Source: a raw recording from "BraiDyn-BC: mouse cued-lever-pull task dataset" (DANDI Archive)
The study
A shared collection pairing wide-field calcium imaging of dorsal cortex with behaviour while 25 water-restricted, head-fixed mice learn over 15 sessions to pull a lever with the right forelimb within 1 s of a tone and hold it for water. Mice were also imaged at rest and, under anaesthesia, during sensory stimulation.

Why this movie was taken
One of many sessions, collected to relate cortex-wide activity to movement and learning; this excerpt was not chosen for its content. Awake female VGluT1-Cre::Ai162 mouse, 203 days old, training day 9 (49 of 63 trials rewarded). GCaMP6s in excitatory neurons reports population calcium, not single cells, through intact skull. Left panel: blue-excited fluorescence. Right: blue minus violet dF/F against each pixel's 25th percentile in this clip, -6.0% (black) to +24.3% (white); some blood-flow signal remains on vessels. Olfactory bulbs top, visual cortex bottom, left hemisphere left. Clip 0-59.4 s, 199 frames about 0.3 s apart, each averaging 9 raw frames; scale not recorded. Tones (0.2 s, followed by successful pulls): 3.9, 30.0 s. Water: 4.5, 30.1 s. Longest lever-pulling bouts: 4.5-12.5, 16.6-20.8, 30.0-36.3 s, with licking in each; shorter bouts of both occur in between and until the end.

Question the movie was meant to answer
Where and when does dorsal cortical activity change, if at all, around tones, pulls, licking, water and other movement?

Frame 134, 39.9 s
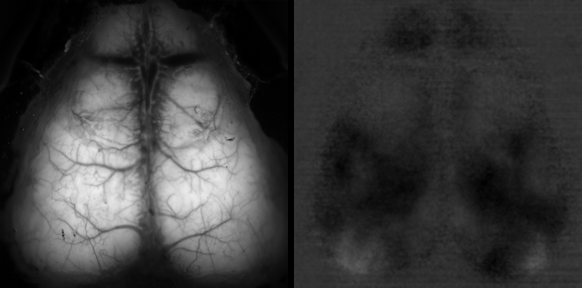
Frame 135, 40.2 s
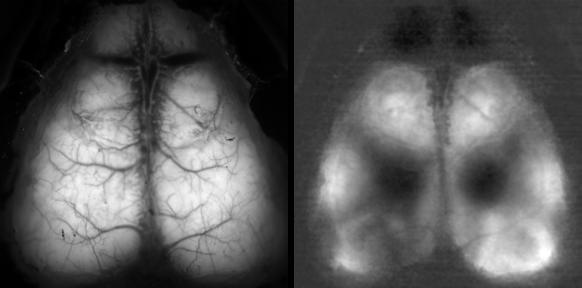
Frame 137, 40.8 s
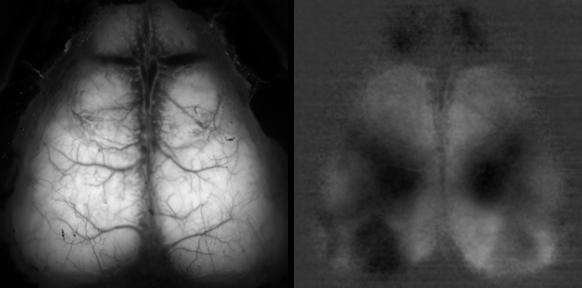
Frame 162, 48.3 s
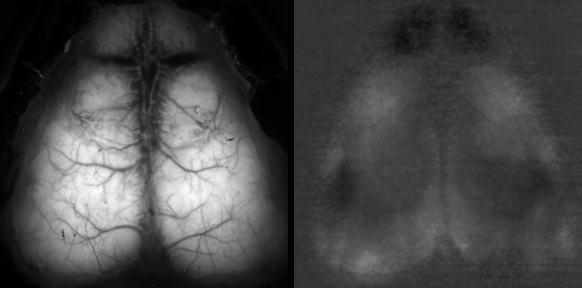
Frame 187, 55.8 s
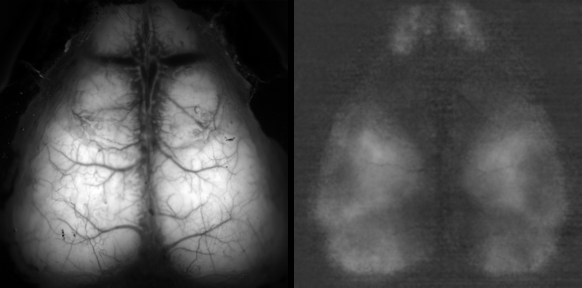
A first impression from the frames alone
Uncued pulling and cortical on-off switching settle into a regular cycle of about 3.5 s in the last 22 s. The notes list pull onsets at 37.7, 41.1, 45.0, 48.2, 51.8, 54.9 and 59.0 s. The intervals are 3.4, 3.9, 3.2, 3.6, 3.1 and 4.1 s: mean 3.55 s, standard deviation about 0.4 s. Earlier onsets (14.5, 16.6, 22.0, 24.7, 30.0 s) are irregular. The cortex keeps pace, with activations near 38.4, 42.3, 45.3, 49.2, 52.5, 55.2 and 59 s separated by near-global troughs. The bulbs peak near 38.7, 42.6, 46.2, 49.8, 53.1 and 55.8 s. No tone or water paces this run. The mouse may be self-timing attempts during a long unrewarded wait, or a slow arousal, breathing or vascular rhythm may gate both firing and movement. The cycle also matters for analysis: a 0.9 s bulb lag is about a quarter cycle, and activity 'before' one pull may be the tail of the previous one. The earlier notes call this cycling without noting its regularity.

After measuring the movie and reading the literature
Early lever pulls recur every 3.5 seconds
In the last 22 seconds of one clip a thirsty mouse pulled a lever and licked about every 3.5 seconds, each time early enough to restart the task's 3–4 second wait and so postpone its own cue, while activity in its cortex and olfactory bulbs rose and fell on a similar but looser cycle.

One mouse, in one 22 s stretch, pulled and licked about every 3.5 s with no tone or water. All six pull intervals are 3.1-4.1 s (SD 0.39 s), three to five times steadier than earlier in the clip. Cortex and bulbs show a matching 3.3 s autocorrelation peak (0.40 and 0.48), which autoregressive noise reaches in 3-4% of simulations for the cortex. The match is loose: eight cortical peaks for seven pulls, one large event with a different pattern and no pull, and cortical phase locking no better than shifted controls (p 0.44).

The first reader asked if a task rule restarts the wait. It does: a pull in the interval adds another 3-4 s. In the logs 18 of 18 timed tones in four movies came 3.0-3.9 s after the last release or miss, and in 7 of 7 gaps of this run the mouse pulled again within 3.5 s. So the tone-free stretch was made by the mouse. One of 34 uncued gaps, 4.9 s in another mouse, does not fit.

The rule also makes intervals look regular, as long gaps end in a tone. Simulated memoryless pullers reach CV 0.20-0.31; the observed 0.11 arises in 0.7-7.3%, resampling the mouse's own gaps gives 1.2-2.5%. The window was picked after looking. Five movies give no full repeat; the same mouse on day 14 has only a four-interval run at 2.9 s. Chance, learned timing and a fixed attempt-lick-pause cycle all remain open.

Is the brain cycle a consequence of the attempts? Probably, but untested causally. A pull kernel from the other session removes most of the 3.3 s periodicity, yet explains only 23% of cortical and 36% of bulb variance, with p 0.04 and 0.065. Resting cortex, before any pull, has transients about as regular (CV 0.29) at roughly 2.4 s, and other mice have slow cycles at 4-6 s. A shared arousal or breathing rhythm is thus a live rival; pupil and breathing were not available. Nine-frame averaging could not create the lever and lick timing, which comes from other sensors.

The nearest precedent, PMC9671502, found pulls spaced near a 3 s lockout in 4 of 6 mice, slow cortical cycles, and warned that repeated pulls create such oscillations. What is left is a new instance: unrewarded, cue-postponing pulls with bulbs and cortex cycling alongside. The practical caution, that 'before' one pull may be the tail of the last, is sound and already in print.

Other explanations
1. Chance grouping of truncated intervals plus choice of window, as the source of the extra regularity (about 40%). For: six intervals, p 0.007-0.073, no full repeat in 5 movies. Against: four-interval run in the same mouse.
2. Learned timing of the 3-4 s wait (about 25%). For: mean 3.55 s equals the programmed wait, licking accompanies pulls. Against: on day 14 the period is 2.9 s, later 2.2-2.4 s; a mouse knowing the rule should withhold. Test needed: whole-session intervals over training; not available.
3. Slow arousal, breathing or vascular rhythm gating both (about 20%). For: 40.2 s event without a pull; rises up to 1.0 s before pulls; resting cortical peaks before any pull are about as regular (CV 0.29, roughly 2.4 s); slow cycles at other periods in other mice. Against: 3.3-3.6 s cycle not present at rest, under anaesthesia or in the first 37 s of this clip. Pupil and breathing test could not be run.
4. Fixed attempt-lick-pause motor cycle (about 15%). For: gap-duration r -0.69. Against: permutation p 0.075, day 14 r only -0.32.
(1-4 are shares for the extra regularity.)
5. Bout-merging artefact (under 5%). Smallest gap in merged clips is 1.2 s, below every run gap but 1.4 s; licks show the same spacing.
6. Display or blood-flow artefact (under 5% for the whole cycle). Midline vessels brighten in some events; residual blood flow was not separately testable.

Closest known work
PMC9671502 (Mitelut 2022; passages opened), the nearest: self-initiated lever pulls for water with a 3 s lockout under wide-field calcium imaging. Inter-pull intervals peak at 3 s in 4 of 6 mice; most session-average pre-pull spectra peak at 0.2-0.6 Hz; pulls favour certain slow phases; oscillations are 'likely enforced by repetitive and stereotyped recent lever pulls'. Same: lockout-length spacing, slow cortical cycle, carry-over warning. Left as new: pulls here are unrewarded and postpone a cue, and the bulbs cycle too, seen in one run of one mouse.
PMC12307678 (opened): the rule and pull-aligned activity, not the run.
PMC13738511 and PMC13746218 (2026 preprint; opened, abstract only): phase of a resting cortex-wide rotational mode at a randomly timed cue predicts pulling. Relevant to rival 3; whether it uses this dataset or covers uncued pulls could not be checked.
PMC9075950 (not opened, abstract opening): periodic lick bouts for regular water with cerebellar ramping; different region and schedule.

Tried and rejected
Poisson null discarded as too weak, since it ignores truncation and dead time. Circular-shift phase locking uninformative in the run; the same test finds locking in mouse 63 (p 0.016 cortex, 0.005 bulbs). My earlier wording that other mice lack such a rhythm is withdrawn: mouse 63 has 0.22-0.56 of power in 0.22-0.36 Hz and slow cycles at 4.2-6.0 s. One-for-one cortical pacing rejected. Bout merging as sole cause rejected. Load-sensor data are 2 s means, too coarse for a 3.5 s cycle. Not testable: pupil, breathing, violet channel alone, direction of cause, other sessions.

